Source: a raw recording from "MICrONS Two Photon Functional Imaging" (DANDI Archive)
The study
The MICrONS project imaged excitatory neurons in about a cubic millimetre of one male mouse's visual cortex (P75-81), where the primary and three higher visual areas meet. The same tissue was later reconstructed by electron microscopy, to ask how visual responses relate to synaptic wiring.

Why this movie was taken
It is one routine recording of many, not chosen for what it shows, and may be uneventful. The mouse is awake, head-fixed on a treadmill, with the screen in its left visual field. Single grey panel: two-photon GCaMP6 fluorescence in excitatory neurons (brighter when calcium rises with firing), one plane 230 µm deep, 1100 x 620 µm, 2.5 µm per pixel. There are 188 frames over 0-59.38 s, about 0.32 s apart, each averaging 2 raw frames, lightly smoothed, with fixed contrast (gamma 0.8). No motion or bleaching correction; the picture may be rotated or mirrored. Screen: drifting oriented noise until 48.9 s (new blocks at 3.8, 18.9 and 33.9 s), rendered 3D scene 49.0-59.0 s, film excerpt from 59.1 s. Mean treadmill speed per 3 s is 0-0.9 cm/s, highest at 15-21 s; pupil radius is 68-78 camera pixels. No cell identities or area borders are marked.

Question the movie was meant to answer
Which cells change brightness, when and where, and does this relate to the stimulus, treadmill movement or pupil size?

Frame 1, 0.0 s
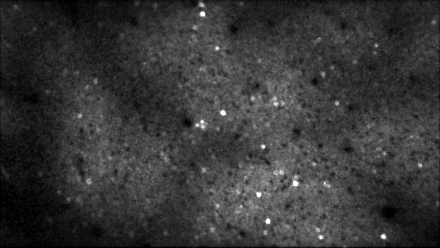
This plane holds excitatory neurons of mouse visual cortex, at a depth that is probably layer 2/3, with their dendrites and axons woven between them. When a pyramidal cell fires, calcium enters through voltage-gated channels and binds GCaMP6, so its soma brightens quickly and then fades over roughly a second as calcium is cleared. In other recordings these cells each prefer certain orientations, directions and places in the visual field, and arousal or running changes their gain. Here, drifting oriented noise, then a 3D scene and a film clip, will show which cells respond to what, in a mouse that barely walks.

At the start, with noise already on the screen, activity looks sparse: a few dozen somata stand out, including a tight group of three or four, while most cells blend into the neuropil. That diffuse haze pools signal from countless fine processes. Two neighbouring cells appear as rings because the indicator is largely excluded from the nucleus. The small dark spots are probably quiet or unlabelled cell bodies, and the larger dark patches are probably blood vessels, which also shadow tissue beneath them. The brightest, filled somata may be firing, or may simply hold much indicator or chronically high calcium; only their change over time can tell.

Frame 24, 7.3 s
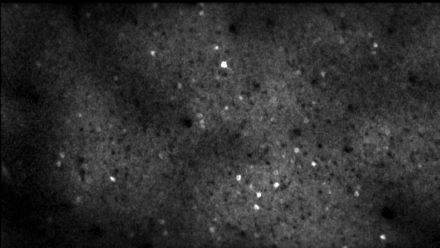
Different pyramidal cells are taking turns to fire, so the active set has largely turned over while activity stays sparse. Several cells that were brightest at the start dim within about 2-4 s, so their brightness was a calcium transient rather than heavy indicator loading. One soma near the upper middle lights by 2.5 s and stays bright, which suggests repeated spiking because a single brief burst should fade sooner. Another in the lower-middle group dims at 2.5 s, then recovers by 3.8 s: it fired again. Near it, one cell brightens by 4.8 s and two more between 6.0 and 7.3 s, while the tight trio flares unevenly and fades.

This staggered order would fit drifting noise sweeping through different cells' preferred orientations, though spontaneous firing would look similar. Some cells switch on before the 3.8 s block, so its onset does not explain the turnover. The neuropil is dimmer by 7.3 s, perhaps from less shared activity, but a focus shift could contribute.

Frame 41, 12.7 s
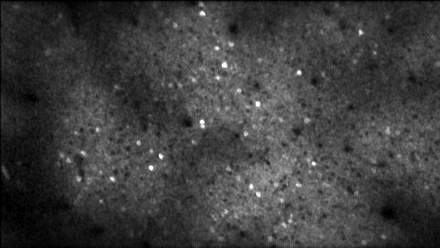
The active set keeps turning over, but by 12.7 s more excitatory cells fire together and the neuropil brightens across much of the field, jumping by almost a fifth in the last frame. A lower-middle cell lights at about 7 s, holds near full brightness from 8.3 to 10.8 s, then fades to about a third by 12.7 s; a plateau lasting over two seconds suggests sustained spiking that stops before GCaMP6 calcium is cleared. The persistently bright upper-middle cell finally declines by 11.7 s, then flares again, confirming that its brightness was activity rather than fixed indicator load. A cell to its right fires by 9.2 s, fades and refires at 12.7 s, joined by two members of the tight trio and several left-side cells.

No new block begins here, so the shared rise could reflect a pattern change within the noise or recurrent drive. Growing arousal is possible but unsupported: average pupil radius is flat at 71-72 and the treadmill is still.

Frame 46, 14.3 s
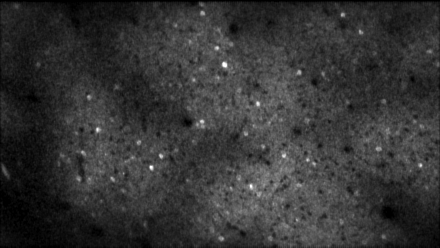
The shared bout of activity is ending, and firing passes to a different set of pyramidal cells. The neuropil holds up until about 13.3 s, then dims across much of the field by 14.3 s, as expected when pooled input from axons and dendrites falls and calcium is cleared. Two lower-middle cells show the staggered recruitment: one lights at 13.0 s, its neighbour to the left at 13.3 s, and both are fading by 14.3 s. Cells on the far right and left join between 13.3 and 14.0 s. In the tight trio, two members fade while the third becomes visible at about 13.7 s.

The persistent upper-middle cell stays bright, so it is probably still spiking. A thin oblique process near the centre, probably a dendrite, appears at 13.3 s; either calcium entered it or the focus shifted slightly. A shift alone would hardly stagger the somata. No new block starts here, so the handover could reflect changing noise or internal dynamics.

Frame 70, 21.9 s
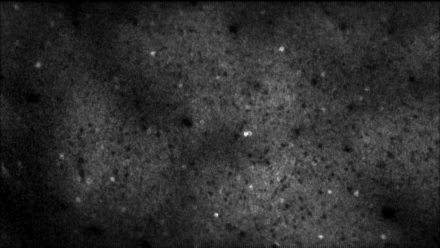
The first bout rebounds before it dies, and a second follows. The neuropil jumps again by 14.6 s and peaks near 14.9 s, at least as high as in the bout to come, as a lower-middle cell refires at 14.6 s; by 15.2 s a bright process runs from it toward its neighbour, probably a proximal dendrite. After a lull at 16.8 s, several lower-middle pyramidal cells light together at 18.1 s as the neuropil brightens, peaking by about 18.7 s; most are fading by 19.4 s and activity is sparse by 21.9 s. The long-active upper-middle cell dims from 15.6 s and stays faint, so its sustained spiking has probably ended.

Near the centre, one soma brightens by 15.6 s and its touching neighbour joins by 18.1 s. The neighbour fades first, while the original cell is still bright at 21.9 s, so the two calcium signals are separable despite their contact; shared input is possible but unproven.

The second bout is under way before the 18.9 s block, so that onset did not start it. It falls in the fastest walking period, but most of the faster half, 18-21 s, sees activity fall, so an arousal gain is not well supported. Other cells light at 19.4 and 20.6 s, perhaps driven by the new pattern.

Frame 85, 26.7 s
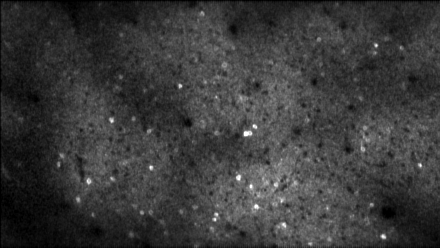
A third shared bout begins abruptly at the end of this interval. Firing stays sparse until 26.0 s, and is at its lowest so far near 22.5 s, but by 26.7 s dozens of pyramidal cells across the field have brightened within about 0.6 s, and the neuropil rises by about a fifth with them. Such rapid, scattered recruitment suggests a common input or a change in network gain.

Beforehand, a few cells hold the activity. The original cell of the central touching pair stays bright throughout, so it is probably spiking repeatedly. Its partner nearly disappears at 23.5 s, then recovers and is strong by 26.7 s. A third cell beside them switches on by 24.1 s and persists. Below, another lights at 22.9 s, dips, then surges by 24.1 s.

No new block starts here and the treadmill is still, so neither is needed for a bout. The pupil is wider: its average radius grows from 70 at 18-21 s to 77 at 24-27 s. Dilation accompanies noradrenergic and cholinergic activity in still mice [PMC5105162], so rising arousal may contribute, although most of that 3 s window is quiet. A pattern change within the noise remains possible.

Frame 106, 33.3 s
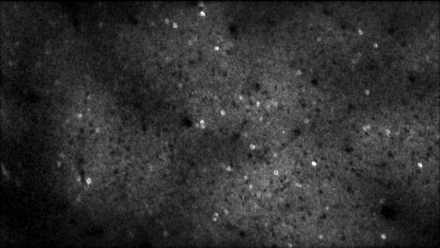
The third bout proves to be a relay more than a single synchronous burst: overall activity crests near 29.5 s, dips, crests again near 30.8 s, then fades by 33.3 s, while the cells carrying it keep changing. The neuropil follows, consistent with two waves of pooled input. Just above the centre, one pyramidal cell fires strongly by 27.9 s, its neighbour joins by 28.9 s, and both are weaker by 31.1 s. The original cell of the central touching pair loses its long-held signal between 28.9 and 31.1 s, after its partner, so its spiking has probably stopped.

Late activity shifts toward the upper middle, where several cells stay bright while many lower-middle cells fade. Beside the dark central patch, members of the tight trio seen at the start return with the second crest, by 30.8-31.1 s, and persist. A right-of-centre cell, active since about 27.9 s, climbs to its strongest at 31.8-32.1 s.

A uniform arousal gain would not readily explain this sequence; changing noise acting on differently tuned cells could, as could recurrent dynamics. The decline precedes the 33.9 s block.

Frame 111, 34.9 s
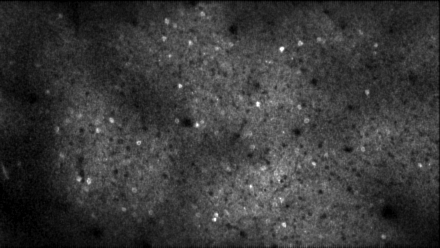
The cortex starts a fourth shared bout, and this one, unlike the earlier three, follows a stimulus change. The third bout keeps decaying through 34.0 s, including in the right-of-centre cell that flared at 32.4 s. Then a few pyramidal cells brighten faintly at 34.3 s, and by 34.6 to 34.9 s many more fire across the left, upper and lower-middle tissue as the neuropil rises. That is about 0.4 to 0.7 s after the 33.9 s block, a delay that fits new visual drive plus GCaMP6's rise time.

Activity also changes hands locally. Beside the dark central patch, the close pair fades while the soma touching it lights at 34.3 s and strengthens by 34.6 s. All three are visible at 34.3 s, so these are separate cells, probably with different tuning, and a focus shift is a weaker explanation. In the lower middle, a pair weakens, then both members surge by 34.9 s.

One match in timing cannot rule out coincidence, since earlier bouts needed no onset.

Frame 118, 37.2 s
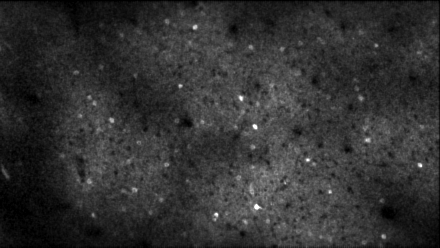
The fourth bout grows while it moves into a new set of strongly firing pyramidal cells, then collapses. The neuropil climbs to its peak at 36.2 s, then falls by about a quarter by 37.2 s, so the pooled signal drops while a few somata hold theirs. A lower-middle cell, indistinct at 35.2 s, flares within one frame at 35.6 s and stays bright, with a short process, probably a proximal dendrite, bright beside it. Near the centre, the cell active at 34.9 s fades as two neighbours, faint at 35.6 s, become intense by 36.2 s. Right of centre, one cell brightens as the cell touching it dims. In the lower-middle pair, the lower member loses half its signal by 36.2 s while its partner persists.

These recruits come about 1.7-2.3 s after the block began, too late to be a simple onset response; evolving noise or recurrent drive is likelier. Dark, inactive cell bodies keep the same contrast against the neuropil throughout, so a focus shift explains little of this.

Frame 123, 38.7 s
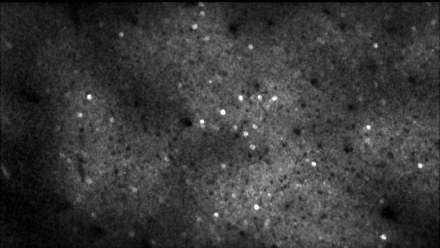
The cortex starts a fifth shared bout after a brief lull, with a cluster of pyramidal cells around the dark central patch among its main recruits. The soma just right of that patch fades steadily from 37.2 s as its calcium clears. Between 38.1 and 38.4 s the neuropil rises and cells switch on both here and far to the left, so the drive is not confined to one spot. Recruitment is staggered: above the patch, a still-active cell is joined by one neighbour at 38.4 s and strongly by another at 38.7 s, while a cell nearer the patch climbs over both frames.

Right of centre, firing passes between close neighbours: one is bright until 37.8 s, while its partner brightens from 37.8 s and dominates by 38.4 s. This opposite change argues for different inputs or tuning, and against a focus shift alone, although 38.1 s looks slightly blurred.

The bout begins about 4.5 s into the block, so evolving noise or recurrent activity is likelier than an onset response.

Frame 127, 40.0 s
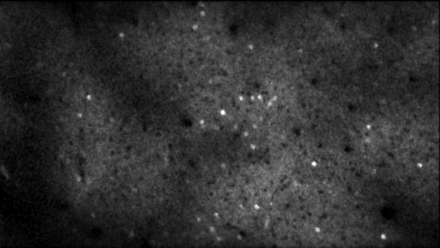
The fifth bout is already ending, little more than a second after it began. The neuropil dims progressively from 39.1 s and many pyramidal cells fade with it, including left-side cells and those bordering the dark central patch, as expected when firing drops and calcium is cleared. A few hold out: the cell above and left of that patch and the right-of-centre cell stay bright through 40.0 s, so they are probably still spiking.

A few cells join during the decline. Near the lower edge, one switches on abruptly at 39.4 s and then weakens only slowly, which suggests a short burst of spikes. In the row above the patch, a faint soma between two active neighbours strengthens by 39.7 to 40.0 s. At the row's right end, one soma dims while an elongated structure touching it brightens; this could be a second cell or a proximal dendrite, and a slight focus shift may help reveal it. No new block occurs, so evolving noise or recurrent dynamics could explain the handover.

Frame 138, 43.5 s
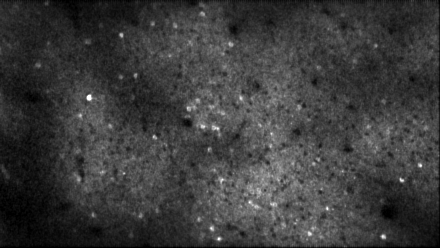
The cortex falls into a lull, deepest near 42.2 s, and then starts a sixth shared bout, with recruits again gathered around the dark central patch. The row above that patch fades by 41.3 s, and the right-of-centre cell dims more gradually, suggesting its spiking tapers off. A few pyramidal cells fire in the lull: a lower-middle cell peaks near 40.6-41.3 s, a soma touching the patch, one of the tight trio, lights briefly at 41.3 s, and a cell farther right flares by 41.9 s and is fading by 42.9 s.

A far-left cell brightens at 42.9 s, ahead of most recruits, and is intense at 43.5 s. By then several cells beside the patch and scattered cells elsewhere have joined, and the lower-middle neuropil has risen. The patch's neighbours now active are mostly not those of the fifth bout, so a shared bout does not engage a fixed local group.

This comes about 9.6 s into the block, so evolving noise or recurrent drive is likelier than an onset response. Inactive dark cell bodies keep their contrast through the rise, so the recruitment is firing rather than a change of focus.

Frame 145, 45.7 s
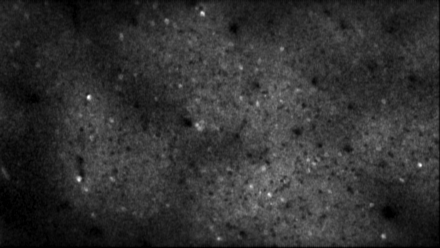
The sixth bout peaks at about 43.8-44.1 s, then firing largely stops and the population's calcium is cleared together. Recruitment is fast and staggered: two pyramidal cells above and right of the dark central patch switch on within one frame at 43.8 s, while a lower-middle cell and one beside a dark vessel-like streak on the left follow at 44.1 s. Most of these then dim smoothly until 45.7 s, as expected if a brief burst is followed by slow GCaMP6 decay, and the neuropil falls with them.

Beside the patch, activity shifts among touching cells. The pair farther right fades after 43.8 s, while several ring-like neighbours nearer the patch brighten and one becomes intense at 44.1 s. Another lower-middle cell lights only by 45.1 s, during the decline, so it probably received later input. The left streak-side cell stays bright, suggesting continued spiking.

No block change or scene onset occurs here, so evolving noise or recurrent drive remains likelier; focus drift alone would not explain the staggered onsets.

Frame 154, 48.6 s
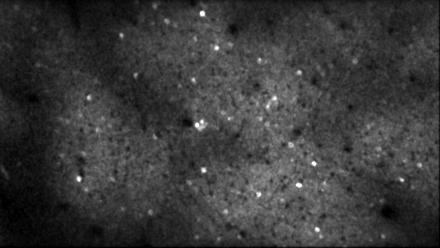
The cortex falls to its quietest point so far at 47.0 s, then begins a seventh shared bout in which strongly firing pyramidal cells are added step by step. Until then most cells and the neuropil fade together. From 47.3 s a tight cluster beside a dark, vessel-like spot near the centre lights up, where the tight trio fired at the start, and by 47.6 s single cells follow below it, near the lower edge and near the top. Two lower-middle cells join by 48.3 s. Another is intense within one frame at 48.6 s, as a pair above and right of centre switches on.

Within the cluster, one member stays bright while the upper one strengthens by 48.3 s and the lower one dips, so touching cells again differ in timing. The neuropil climbs by about 40% from its low, but that brings it only about a tenth above its usual level, so the pooled recovery is substantial yet this is still an ordinary bout.

The bout precedes the 49.0 s scene, which cannot have triggered it. Evolving noise or internal dynamics could. The streak-side cell dims and recovers, so it probably fired again.

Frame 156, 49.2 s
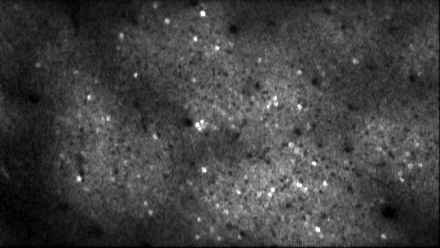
The cortex adds a broad wave of firing to the seventh bout just as the 3D scene replaces the noise. Neuropil and somata stay level or dim slightly until 48.9 s; by 49.2 s the neuropil has jumped by about a quarter, the largest single-frame rise so far, and many pyramidal cells have brightened across the lower-middle, upper and far-right tissue. One cell right of the pair above and right of centre lights within that single frame, and the cluster's lower member regains strength.

This comes only about 0.2 s after scene onset. A fast visual response is possible, since in other work spikes reach mouse visual cortex within about 0.1 s and GCaMP6 begins rising soon after. However, the pair's third neighbour and two lower-middle recruits are already faint at 48.9 s, so some drive probably began earlier. Another lower-middle cell, intense at 48.6 s, fades as its neighbours light.

Inactive dark cell bodies keep their places and do not sharpen relative to the neuropil, so a focus shift explains little of this rise. Whether it lasts will help separate a response to the scene from one more wave of the bout.

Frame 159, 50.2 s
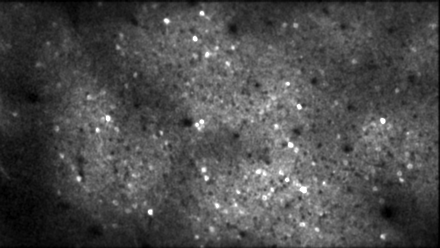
The scene lifts the cortex above anything seen during the noise: by 50.2 s the neuropil is about a fifth brighter than at the peak of any earlier bout, and more pyramidal cells are active at once. The rise spans left, middle and right tissue alike, and somata keep switching on even as fine detail softens slightly by 50.2 s, so it is real firing and not a passing focus shift.

The cells active before the scene give way: the trio above and right of centre fades from 49.5 s, and the lower-edge cell dims steadily. Meanwhile, upper-middle, left and far-right cells brighten from 49.5 s and strengthen by 49.9 s, about 0.5-0.9 s after scene onset. More lower-middle cells follow by 50.2 s, including one beside an already bright soma. In a pair right of centre, the lower cell leads at 49.5 s, then weakens as the upper one flares.

The timing, size and turnover fit replacement of noise-driven input by scene features that suit other cells, with GCaMP6 lagging their spikes. Arousal is a weaker explanation here, since the pupil averages only 70 at 48-51 s and the treadmill is still. One onset cannot prove the cause.

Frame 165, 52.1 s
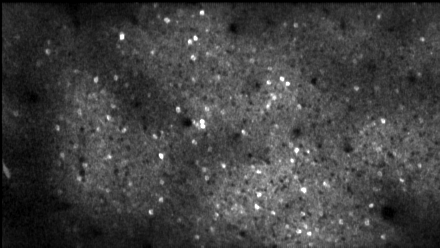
The scene-time activity reaches its peak and then breaks, while the cortex keeps handing firing to new pyramidal cells. The neuropil climbs to its brightest so far at 50.5 s, about 65% above its usual level during the noise, stays high until about 51.4-51.8 s, then falls sharply by 52.1 s, leaving a sparser set firing strongly. Cells right of the upper middle lead the handover: a touching group lights at 50.5 s, is intense by 50.8-51.1 s and then weakens, while a few somata just above it come on by 51.1 s and persist. In the lower middle, one cell jumps up at 51.1 s and another at 51.4 s, with a short bright process that is probably a proximal dendrite. Cells farther left light at 51.4 s.

In the pair right of centre, the lower cell refires at 51.8 s after the upper one fades, reversing their earlier exchange. In the cluster beside the vessel-like spot, a cell touching the persistent upper member brightens at 51.8 s as the left one fades.

These recruits come 1.5-2.8 s after scene onset, too late for a simple onset response. A changing scene or recurrent drive is likelier, and focus drift would not stagger them this way.

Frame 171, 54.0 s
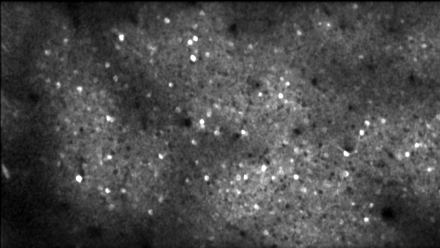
The cortex completes the seventh bout's decline and starts an eighth, again with a largely new set of pyramidal cells. Most lower-middle cells and the neuropil fade until about 52.7 s, as calcium is cleared faster than new spikes add it. Even this low sits about a tenth above the usual level during the noise, with more cells active than at the peak of the noise bouts, so the raised state outlasts the wave. A few cells fire before the wider rise: the left streak-side cell flares at 53.0 s and stays intense, and a soma below the trio right of the upper middle also brightens then. One lower-middle cell follows at 53.3 s, three more by 53.7 s, and far-right cells join from 53.3 to 54.0 s as the neuropil rises.

At 54.0 s, a right-side soma beside a dark, probably vascular spot lights within one frame, with thin processes that are probably its dendrites filling with calcium.

The bout begins 4-5 s after scene onset, so changing scene content or recurrent drive is likelier than an onset response. The pupil has widened to an average of 75, so arousal may now contribute.

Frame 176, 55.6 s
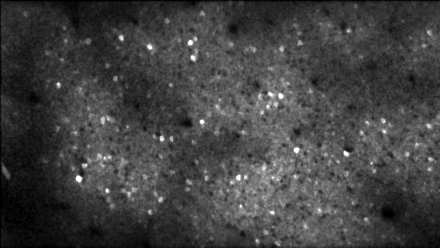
The eighth bout passes its peak as a relay: pooled firing falls while individual pyramidal cells are still being recruited. The neuropil stays high until about 54.6-54.9 s, then dims by 55.6 s, and several earlier lower-middle and far-right cells fade with it. An upper-left cell switches on at 54.3 s, and in the lower-middle pair the left member strengthens by 54.6 s as its partner weakens. Right of the upper middle, a persistent soma gains an intense neighbour at 54.6 s, then several dimmer, partly ring-like ones by 54.9 s. A right-of-centre cell lights within one frame at 55.3 s and holds, suggesting a strong burst.

The soma beside the vascular spot stays intense, but its processes fade between 54.3 and 54.9 s. Thin dendrites usually clear calcium faster than somata, yet a focus shift could also hide them and expose the new rings.

These recruits arrive 5-6 s after scene onset, so changing scene content or recurrent drive remains likelier than an onset response.

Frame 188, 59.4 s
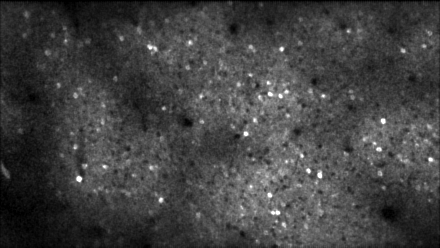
The cortex runs through a ninth shared bout and ends the recording with another handover between pyramidal cells. The neuropil rises again from 56.5 s to a peak at 57.5 s, clearest in the left and lower-middle tissue, then eases and levels off through 59.4 s, still about a quarter above its usual level during the noise. The right-of-centre cell that flared at 55.3 s holds until about 56.8 s, then fades by 57.5 s, consistent with a spike train of over a second and then calcium clearance. In the lower middle, one cell lights at 56.2 s and dims by 56.8 s as two below it switch on; another joins by 57.5 s. Two cells farther right follow at 58.1 s, and far-right cells strengthen by 58.7-59.4 s. The left streak-side cell stays bright, probably through repeated spiking.

This bout falls within the 3D scene, so changing content or recurrent drive could produce it. The first cell of the central touching pair stirs at 59.1 s and is bright at 59.4 s, about 0.3 s after the film began, too little time to assign a cause. Across the recording, bouts recur with changing membership, but the scene stands apart: it brings a large, lasting rise, largely in cells quiet during the noise. The pupil widens to 76-78 by this time, so arousal may help sustain it; neither cause is proven.

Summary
Pyramidal cells in this plane fire in sparse turns. Their spikes admit calcium, GCaMP6 brightens their somata within a frame or a few, and the signal fades over about a second or more as firing falls and calcium is cleared. Some cells hold a plateau for seconds, which implies sustained spiking. Pooled activity in axons and dendrites makes the neuropil rise and fall.

I saw about nine shared bouts, strongest near 13.0-13.3 (with a rebound at 14.9), 18.1-18.7, 26.7-31, 36.2, 38.7, 44.1, 50.5, 54.3-54.9 and 57.5 s. Lulls near 16.8, 22.5, 33.7, 37.2, 42.2, 47.0 and 52.7 s separated most of them. Most bouts were relays, with cells switching on as others dimmed, and membership changed each time. The last three bouts, during the 3D scene, were the largest and rode on a raised level. Inactive dark cell bodies kept their places and contrast throughout, so focus shifts explain little of this.

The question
The movie answers this partly. Which cells change, when and where is clear: somata across the whole field do so, with frequent recruitment in the lower-middle tissue and around the dark central patch, as 0.0, 26.7, 40.0, 49.2 and 59.4 s show.

The clearest link is to the 3D scene. The neuropil jumped by a quarter within about 0.2 s of its onset, the largest single-frame rise, and averaged about 35% above the noise period; even its lull at 52.7 s stayed above the noise average. Some 330 cells were active in the scene's ten seconds, against roughly 75-130 in ten seconds of noise, and about two thirds of the scene's cells had not been active before. However, a bout was already building from 47.3 s, this is a single onset, and scene onsets in three other recordings from this mouse were not followed by a consistent rise. A scene response is therefore probable but unproven. Among noise blocks, only the 33.9 s one was followed by a clear bout (34.3-34.9 s). The film had too little time.

Walking explains little: speeds were tiny, and activity fell through most of the fastest period, 18-21 s. Pupil size, known only as 3 s averages, did not follow the neuropil during the noise; its widest noise-time average (76-77, at 24-30 s) accompanied an ordinary bout. It averaged only 70 as the scene began and grew to 75-78 later, so dilation may have helped sustain the late activity but is a poor explanation for its onset. In other work, noradrenergic and cholinergic activity leads dilation by about a second or more [PMC5105162], so finer pupil timing is needed.

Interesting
1. The scene engages a largely different population. Scene features may suit cells the noise leaves quiet, or brain state may have changed at the same time. I am sure of the rise and turnover but only moderately sure of the cause. Repeated scene onsets, aligned to pupil and compared with grey-screen periods, would test it.

2. Touching cells often change in opposite directions, as in the right-of-centre pair at 37.8-38.4 s and the cluster beside the vessel-like spot at 47.6-48.3 s. Close neighbours may receive different inputs or have different tuning. I am fairly sure of the timing but unsure of the cause. Neuropil-corrected tuning, matched to synapses in the electron microscopy, would test it.

3. Bouts share few cells. Neighbouring bouts have roughly 7-42% of their active cells in common, most within the long third bout, and widely separated ones often under 10%. Bouts come irregularly, about 2.5-11 s apart. Yet some cells return often: the tight trio beside the vessel-like spot fires at the start and near 12.7, 31, 44 and 47-52 s. They may share preferred features or belong to a recurring ensemble; this is a guess. Repeated identical clips would separate these possibilities.

